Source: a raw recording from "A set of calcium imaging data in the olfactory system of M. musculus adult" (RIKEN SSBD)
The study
In vivo two-photon GCaMP imaging of the adult mouse olfactory system, from sensory neurons to mitral/tufted (M/T) cells, comparing activity during nasal airflow (natural breathing, artificial sniffing or continuous flow) and during odors at several dilutions.

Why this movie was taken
It is one trial of a series giving valeraldehyde or benzaldehyde (1:100) under periodic or continuous airflow. This one is valeraldehyde with periodic airflow, one artificial sniff per 0.6 s; odor, dilution and airflow are inferred from labels (sniff period also from the series' signals). The tissue is olfactory bulb, M/T cells (dendrites in glomeruli, inferred); GCaMP variant not recorded. Both panels show the same 509 x 24 µm strip, 0.66 µm per displayed pixel. Top: fluorescence (gray, fixed contrast, lightly smoothed). Bottom: dF/F against the 47-52 s mean, blurred by 4 µm: black no change, red +30%, yellow +80%, white +150% or more, blue -25%, cyan -50%. There are 207 frames, 0.106 s apart, each the mean of 3 scans, covering 47.0-68.8 s of a 76 s recording. Stimulus times are not recorded; odor onset near 54 s is inferred from other sampled trials, offset unknown. No motion or bleaching correction; detector offset not subtracted. The trial was not chosen for its content and may be uneventful.

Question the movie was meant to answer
Does M/T-cell calcium signal change with artificial sniffs or with the odor, and if so when, where along the strip and in which direction?

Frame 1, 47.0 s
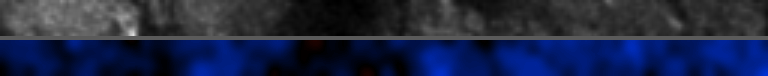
Mitral and tufted cells, the olfactory bulb's output neurons, send apical dendrites into glomeruli, where each tuft is excited by axons of sensory neurons sharing one receptor type. Periglomerular and short-axon cells shape that input, and granule cells inhibit the mitral and tufted cells through their lateral dendrites. GCaMP reports the calcium that enters when these cells depolarize and fire. In other work, airflow alone can drive sensory neurons, partly through their mechanosensitivity, so each artificial sniff could pace the bulb before any odor arrives. Valeraldehyde should then excite some glomeruli and perhaps suppress others.

The strip probably crosses several glomeruli: a brightly labelled, grainy patch of neuropil at one end, a medium-bright patch beyond a narrow, poorly labelled cleft, and dimmer patches across a dark gap that may be a vessel or poorly labelled tissue between glomeruli. The cells are now in a low-calcium moment of the pre-odor period, since the labelled tissue sits below its own 47–52 s mean, by about 6% in the brightly labelled patch and 10–13% elsewhere. The dark gap barely departs from baseline, as expected where there is little indicator, though unsubtracted detector offset also shrinks changes there. So broad a dip suggests a shared trough between sniffs, but slow drift or a small focus shift could look the same, and one frame cannot show rhythm.

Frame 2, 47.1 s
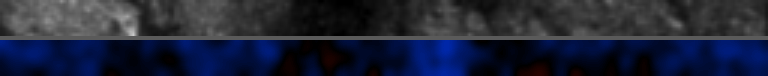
The mitral and tufted cell dendrites in the dim neuropil beyond the dark gap have come back to about their pre-odor mean within one 0.1 s frame, with only faint specks above it. The tuft region next to the gap stays at about -11%, the brightly labelled and medium-bright patches also stay low, and the far end has only partly recovered. If this is calcium, some dendrites have begun to depolarize and admit calcium while their neighbours have not. An artificial sniff could do that, because in other work glomeruli differ in the strength of their airflow drive (PMC13116878), and fast GCaMPs can begin rising within about 100 ms.

The uneven recovery does not rule out a trough shared by the whole strip, since glomeruli could leave it with different delays. It argues against uniform drift, but not against a slight tissue shift or noise in dim neuropil. The change is small and seen only once, so sniff coupling remains a guess until it recurs at about 0.6 s.

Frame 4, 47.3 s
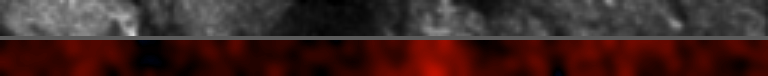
Mitral and tufted cell dendrites along most of the strip now take in calcium in one small wave, and they do not all start together. The far neuropil crosses above its pre-odor mean first, while the tuft next to the dark gap is still near or below its own. About 0.1 s later that tuft overtakes the rest, swinging from the deepest dip at 47.1 s to the largest rise, roughly +15%. The brightly labelled patch climbs more modestly, to about +8%, and the poorly labelled cleft at its edge stays near baseline.

This is what one artificial sniff would probably produce: airflow excites sensory neurons, whose glutamate depolarizes the tufts, with strength and latency differing between glomeruli. The stagger fits one shared trough left with different delays and argues against a uniform brightness change. The grain holds its place, though a small focus shift remains possible. Sniff coupling still needs repetition.

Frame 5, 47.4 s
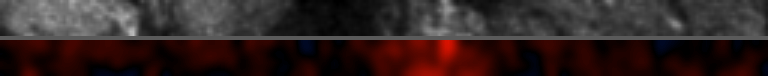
The mitral and tufted dendrites now fall out of step. Calcium in the far neuropil, which rose first, has dropped from about +10% to near its pre-odor mean, and the brightly labelled patch has lost about half of its rise. The tuft beside the dark gap, which rose last, stays at roughly +15%, with its strongest signal, up to nearly +30%, along a narrow bright process.

Different latencies and durations are what one sniff would produce if this glomerulus receives stronger or later airflow drive, while weaker drive elsewhere is already ending. Periglomerular inhibition could help cut the early responses short, and pumps then clear the calcium; neither is visible here. The far neuropil's fall of several percent in about 0.1 s is plausible for a fast GCaMP, though slight tissue movement could add to it. The persistence in the tuft makes a strip-wide brightness change less likely, but a local focus shift remains possible.

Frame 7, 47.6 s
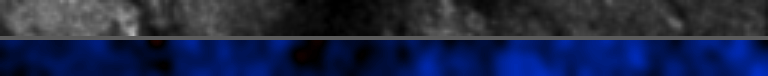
The mitral and tufted cells return to a low-calcium state all along the strip, and they leave the wave in the order they joined it. The far neuropil falls below its pre-odor mean first and reaches roughly -15%. The tuft beside the dark gap lags: about 0.1 s earlier most of it was near its mean and its narrow process was still raised, and now both are below. The brightly labelled patch dips less.

This low comes about 0.6 s after the one at 47.0 s, the first hint of the sniff period, though one cycle is not yet a rhythm. Between sniffs, sensory drive would wane, inhibition might hold firing down, and calcium would be pumped out. A dip below the mean need not be active inhibition, because that mean averages over peaks and troughs. The preserved lag favors glomerulus-specific timing over uniform dimming, but tissue movement locked to airflow could contribute to so quick a fall.

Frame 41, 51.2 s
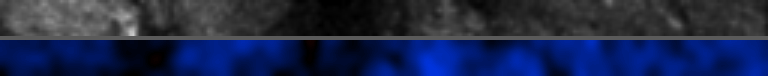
The mitral and tufted cells are still cycling between small calcium rises and troughs, and the wave recurs in the same order. The far neuropil rises above its mean while the tuft beside the dark gap is still slightly below. That tuft joins about 0.1 s later and stays raised as the far neuropil fades, and by 51.2 s the whole labelled strip is low again, with the tuft among the deepest at roughly -15%. The brightly labelled patch follows with a delay between those of the far neuropil and the tuft, as in the first wave.

Troughs have recurred about every 0.6 s since 47.0 s without a missed cycle, so airflow probably paces these cells before odor; in a continuous-airflow trial of the same strip, no such waves appear before odor. The repeated delay, a little under 0.1 s, suggests that each glomerulus keeps its own latency, perhaps set by sensory drive and local inhibition. Lateral movement with each sniff is only about 0.1 µm, too little to make these waves, but airflow-locked focus movement remains possible. Similar troughs over seven cycles show little drift or adaptation.

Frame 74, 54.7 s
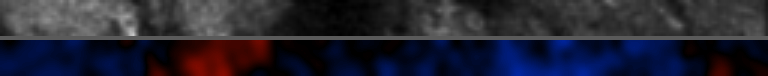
The mitral and tufted cells run through another sniff-like wave, but dendrites in the medium-bright neuropil between the cleft and the dark gap now hold their calcium longest. After a strip-wide trough at 54.2 s, the far neuropil recovers first and is raised at 54.4 s together with this patch, while the tuft across the gap catches up only at 54.5 s. By 54.7 s that tuft, the brightly labelled patch and most of the far neuropil are below their means, and the far end is near its own, yet this patch stays at roughly +10%.

The trough at 54.2 s still fits the 0.6 s rhythm. Valeraldehyde may have begun to prolong sensory drive to this glomerulus, as onset is inferred near 54 s. The rise itself is no larger than earlier sniff waves, but just before earlier troughs this patch had usually fallen to its mean or below, so an odor response just starting is likelier than a slow sniff response. A patch that stays raised through coming troughs would favor odor; so local a change argues against strip-wide brightness drift.

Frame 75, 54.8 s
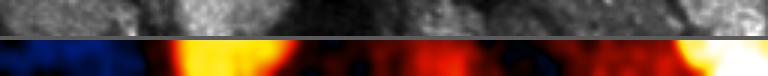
The mitral and tufted cells have broken from the sniff pattern, probably because valeraldehyde now strongly drives selected glomeruli. In one 0.1 s step, the far-end dendrites jump from about their mean to around +150%, up to a sharp oblique border. The patch between the cleft and the dark gap climbs from roughly +10% to +80%. It rose first, so the lingering signal at 54.7 s was probably the start of this response. The far end overtook it, perhaps through stronger input.

The tuft beside the gap rises to about +25% and much of the remaining far neuropil to about +15%, when a trough was due; dim tissue just beyond the tuft is still near its mean. Weaker or later odor input could do this, though scattered light from active neighbours may contribute. The brightly labelled patch stays modestly low, which an ordinary sniff trough explains without odor-evoked inhibition. Such large, sharply bounded rises in neuropil that keeps its place strongly favor calcium entry over tissue movement.

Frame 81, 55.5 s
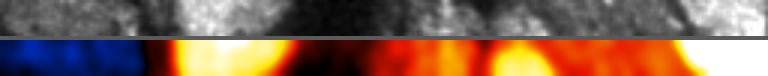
The mitral and tufted cells now answer valeraldehyde with different mixtures of sustained and sniff-paced calcium. The far end stays near or beyond the +150% limit of the change map, but its fluorescence still follows the sniff, dipping to about +170% at 55.4 s and regaining about +220% by 55.5 s. The patch between the cleft and the dark gap is the steadiest, holding near +120%. The far neuropil surges to over +100% by 55.0 s, then falls to about +35% by 55.4 s. A small rounded patch beside it, probably a separate glomerulus, peaks about 0.1 s later, dips at 55.4 s when a sniff trough was due, and rebounds by 55.5 s. The tuft by the gap climbs more slowly, to roughly +50%.

Longer-lasting sensory drive could sustain the steady response, though indicator near saturation could also flatten it; feedback inhibition may cut the others between sniffs. The brightly labelled patch stays below its mean through a whole cycle, recovering only to about -3% near 55.1 s, so odor-evoked inhibition from neighbouring glomeruli is now likelier than the ordinary trough I proposed; reduced sensory drive could also contribute.

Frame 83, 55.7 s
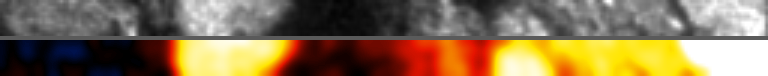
The mitral and tufted cells go through another sniff cycle on top of their odor response. Dendrites in the far neuropil rise from about +40% to +80% by 55.6 s and then level off, roughly 0.6 s after their surge at 55.0 s. The rounded patch beside them climbs further, to about +135%, and the far end again reaches about +230%. Each sniff probably delivers a fresh pulse of valeraldehyde to their sensory neurons. The far neuropil's peak is lower than its first, which could reflect sensory adaptation or growing feedback inhibition, though two cycles cannot show a trend.

The tuft by the gap slips from about +50% to +40% while these neighbours rise, and the dim tissue at its gap-side edge fades more. It now peaks ahead of the far neuropil, the opposite of its lag before odor, which weakens my suggestion that scattered light feeds its signal. The patch between cleft and gap holds near +120%.

The brightly labelled patch recovers from about -11% to near its mean, so its suppression is not steady as I implied: sniff-driven excitation probably overcomes inhibition briefly, or the inhibition itself waxes and wanes.

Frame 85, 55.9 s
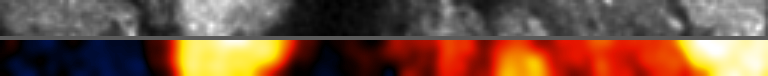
The mitral and tufted cells now fall together toward the trough expected near 56.0 s, while still responding strongly to valeraldehyde. Calcium in the far neuropil drops from about +85% through +60% to +30%, and the rounded patch from roughly +130% to +60%. The far end falls with them, from about +215% to +130%; the limit of the change map hides the start of this fall, but its fluorescence shows it. Its response is therefore strong and clearly paced by the sniff.

The patch between the cleft and the dark gap loses least in proportion, slipping to about +105%. Longer-lasting sensory drive or weaker feedback inhibition could bridge the sniffs there; indicator near saturation could also flatten it.

The brightly labelled patch comes nearest its mean at 55.8 s and has only begun to slip by 55.9 s. This peak falls close to where its pre-odor rhythm would place it, so the patch seems to keep its own sniff response on a lowered mean, as expected if odor-period inhibition or reduced drive sits beneath it. The tuft by the gap declines to about +25%.

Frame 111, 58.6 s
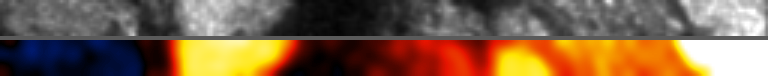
The mitral and tufted cells still answer valeraldehyde about four seconds after the response began, but the calcium left between sniffs has shrunk and the sniff rhythm is clearer. Far-neuropil dendrites fall from about +55% almost to their pre-odor mean at 58.4 s, then return to +55% by 58.6 s; their trough at 55.4 s was about +35%. The rounded patch also peaks lower, near +85%, and the tuft by the gap near +27%. Sensory adaptation and stronger feedback inhibition could both contribute; in other work mitral cells adapt to maintained odor, most where the first response is strongest (PMC5719977). Bleaching alone would not restore each peak.

The patch between cleft and gap now dips from about +100% to +60% at 58.3 s and recovers, so it no longer bridges the sniffs as well as at first. The far end dips to about +90%, then returns to about +200%.

The tuft now recovers about 0.06 s before the far neuropil, reversing the pre-odor order; odor has probably changed their relative drive or inhibition. The brightly labelled patch comes nearest its mean at 58.2 s, is lowest, near -11%, at 58.4 s when the far neuropil is also lowest, and is rising again by 58.6 s. It thus dips and recovers with its neighbours rather than opposite to them, which favors a lasting downward shift over inhibition pulsed by each neighbour's response.

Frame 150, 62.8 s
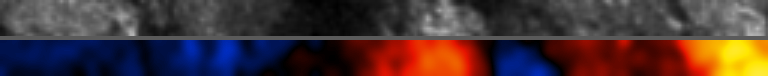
The mitral and tufted cells have left the broad valeraldehyde response, probably because odor delivery has ended, although offset was not recorded. After a last sniff peak near 60.4 s, calcium in the patch between cleft and gap decays smoothly from about +90% to its mean by 61.8 s, with no new sniff peak, and then sinks to about -10%. The rounded patch, recently near +85%, now stays below its mean throughout a cycle. Lingering inhibition or sensory adaptation could cause these undershoots; bleaching may contribute. The far neuropil has fallen to around its mean.

The far end also falls to about its mean by 61.4 s, skipping a sniff, and then comes back, with peaks of about +57% at 61.7 s, +109% at 62.2 s and another rise now under way. A response that stops and then grows does not fit residual odor washing out; release from inhibition, recovery from adaptation or heightened excitability fits better. The tuft by the gap likewise dips to about -10% and then pulses to +50%, swinging more widely than before odor or in most odor sniffs, which argues further against scattered light. Off-responses are known in juxtaglomerular neurons (PMC3578271).

The brightly labelled patch rises just above its mean at 61.1 s, in the first sniff after the collapse and for the first time since odor onset, as if briefly released from suppression. It then sinks again, peaking with the tuft and far end, so lasting inhibition or slow drift may hold it down.

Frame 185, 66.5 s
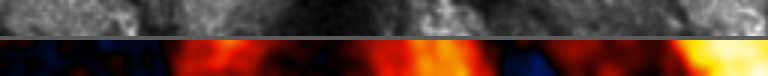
The mitral and tufted cells have recovered sniff-driven activity after the valeraldehyde response, and some now follow each sniff more strongly than before odor. The patch between cleft and gap, weakly modulated and mostly 10–15% below its mean until about 65 s, crosses above it at 65.2 s and now swings from roughly -5% to +25%, rising ahead of the tuft and far end. Its silence was therefore temporary, as expected if sensory adaptation or lingering inhibition wore off, and not bleaching.

The far end pulses to about +130% at 62.9 s and still reaches +115%, roughly ten times its pre-odor peaks, so its return after odor is lasting rather than a single rebound. Release from inhibition or heightened sensory or mitral/tufted excitability seems likelier than residual odor; a changed airflow is also possible. The tuft keeps its large pulses, from near its mean to about +50%.

The far neuropil is back to roughly its pre-odor swing. The brightly labelled and rounded patches reach only about their means at each peak, and the rounded patch sinks to about -20% in between, so recovery differs between glomeruli. The trough at 66.2 s still fits the 0.6 s rhythm.

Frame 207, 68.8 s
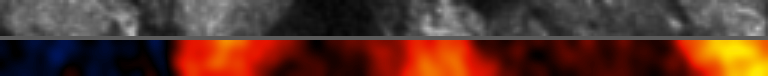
The mitral and tufted cells are still driven by each sniff, and the rounded patch has partly recovered from valeraldehyde. Its dendrites now swing from about -20% to +7%; the peaks approach their pre-odor size, but the troughs are still deeper, so its inhibition or sensory adaptation has eased enough for a sniff to overcome it without being gone.

The patch between cleft and gap has gone beyond recovery: it stays at or just above its mean even at the 68.6 s trough and peaks near +35%. It also refills slightly ahead of the tuft, which swings from about its mean to +47%. Stronger sensory drive or reduced inhibition could explain this overshoot; bleaching could not. The far end's peaks have meanwhile shrunk from about +115% at 66.5 s to +90% at 68.3 s, so its enhanced response is fading as the other patch's grows.

The brightly labelled patch still only reaches its mean at peaks. The trough fits the 0.6 s rhythm, suggesting that odor left the sniff timing intact but changed each glomerulus's gain for over ten seconds after onset.

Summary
Sensory neurons sharing one receptor type excite mitral and tufted tufts in a glomerulus, while local interneurons shape that drive. Before odor, from 47.0 s, the dendrites took in and cleared calcium in small waves every 0.6 s, the far neuropil leading the tuft beside the dark gap by just under 0.1 s. At 54.7–54.8 s, probably as valeraldehyde arrived, the patch between cleft and gap rose to about +80% and the far end to about +150%, then beyond +200%. The far neuropil and rounded patch followed about 0.1 s later with strong, sniff-modulated responses; the tuft rose to about +50%. The brightly labelled patch kept its sniff rhythm but on a lower mean. Over about ten sniffs troughs deepened and peaks shrank, consistent with adaptation or feedback inhibition. After 60.5 s, probably when odor ended, the responses collapsed. The far end touched its mean by 61.4 s and then regrew to sniff pulses of about +130% by 62.9 s, and the tuft pulsed more widely than before odor. The patch between cleft and gap undershot until about 65 s and then regained sniff pulses larger than before odor. By 68.8 s the rounded patch had partly recovered, and the far end's pulses were fading.

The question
The movie answers it clearly for odor and well for sniffs. Calcium rises abruptly at 54.8 s in the patch between cleft and gap and at the far end, and by 54.9–55.0 s also in the far neuropil and rounded patch; the tuft rises less. The brightly labelled patch goes modestly down, by about 6% on average. Every labelled patch also rises and falls with a 0.6 s period before odor, by roughly 7–14% either side of its mean. These pre-odor waves are absent in a continuous-airflow trial of the same strip, and sniff-locked lateral movement is only about 0.1–0.2 µm, so airflow-driven calcium is the best explanation; focus movement is not excluded. Stimulus times are not recorded, so odor onset and offset are inferred. The change map hides the far end's peaks, but its fluorescence shows sniff-paced swings reaching about +230%.

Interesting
1. The far end falls to its mean after odor, then regrows to pulses about ten times its pre-odor size; the tuft is also enhanced, and the patch between cleft and gap undershoots before overshooting. A second valeraldehyde trial repeats this sequence, while with continuous airflow the far end stays silent after odor, so its after-response seems to need sniff pulses. Lingering odor would not first vanish, which favors release from inhibition, recovery from adaptation or raised excitability. I am confident of the change, not its cause. Imaging sensory terminals and M/T dendrites together, with blank trials, would separate input from bulb effects.

2. In the patch between cleft and gap, sniff troughs deepen from about +115% at 55.4 s to +55% at 59 s and then level off, while peaks fall only from about +125% to +97%. Inhibition may build, sensory drive may become more phasic, or the indicator may leave saturation. I am sure of the pattern. Diluting the odor and blocking GABA receptors would test these.

3. The brightly labelled patch loses its positive peaks during odor, rises just above its mean in the first sniff after the collapse, and then stays low. Its troughs coincide with its neighbours', which argues against inhibition pulsed by each neighbour's response and for a sustained shift. The second valeraldehyde trial shows the same loss and release but largely recovers its peaks afterwards, so the odor-period suppression looks real, whereas the late depression could be drift. Odor-free trials and local GABA blockade would help.

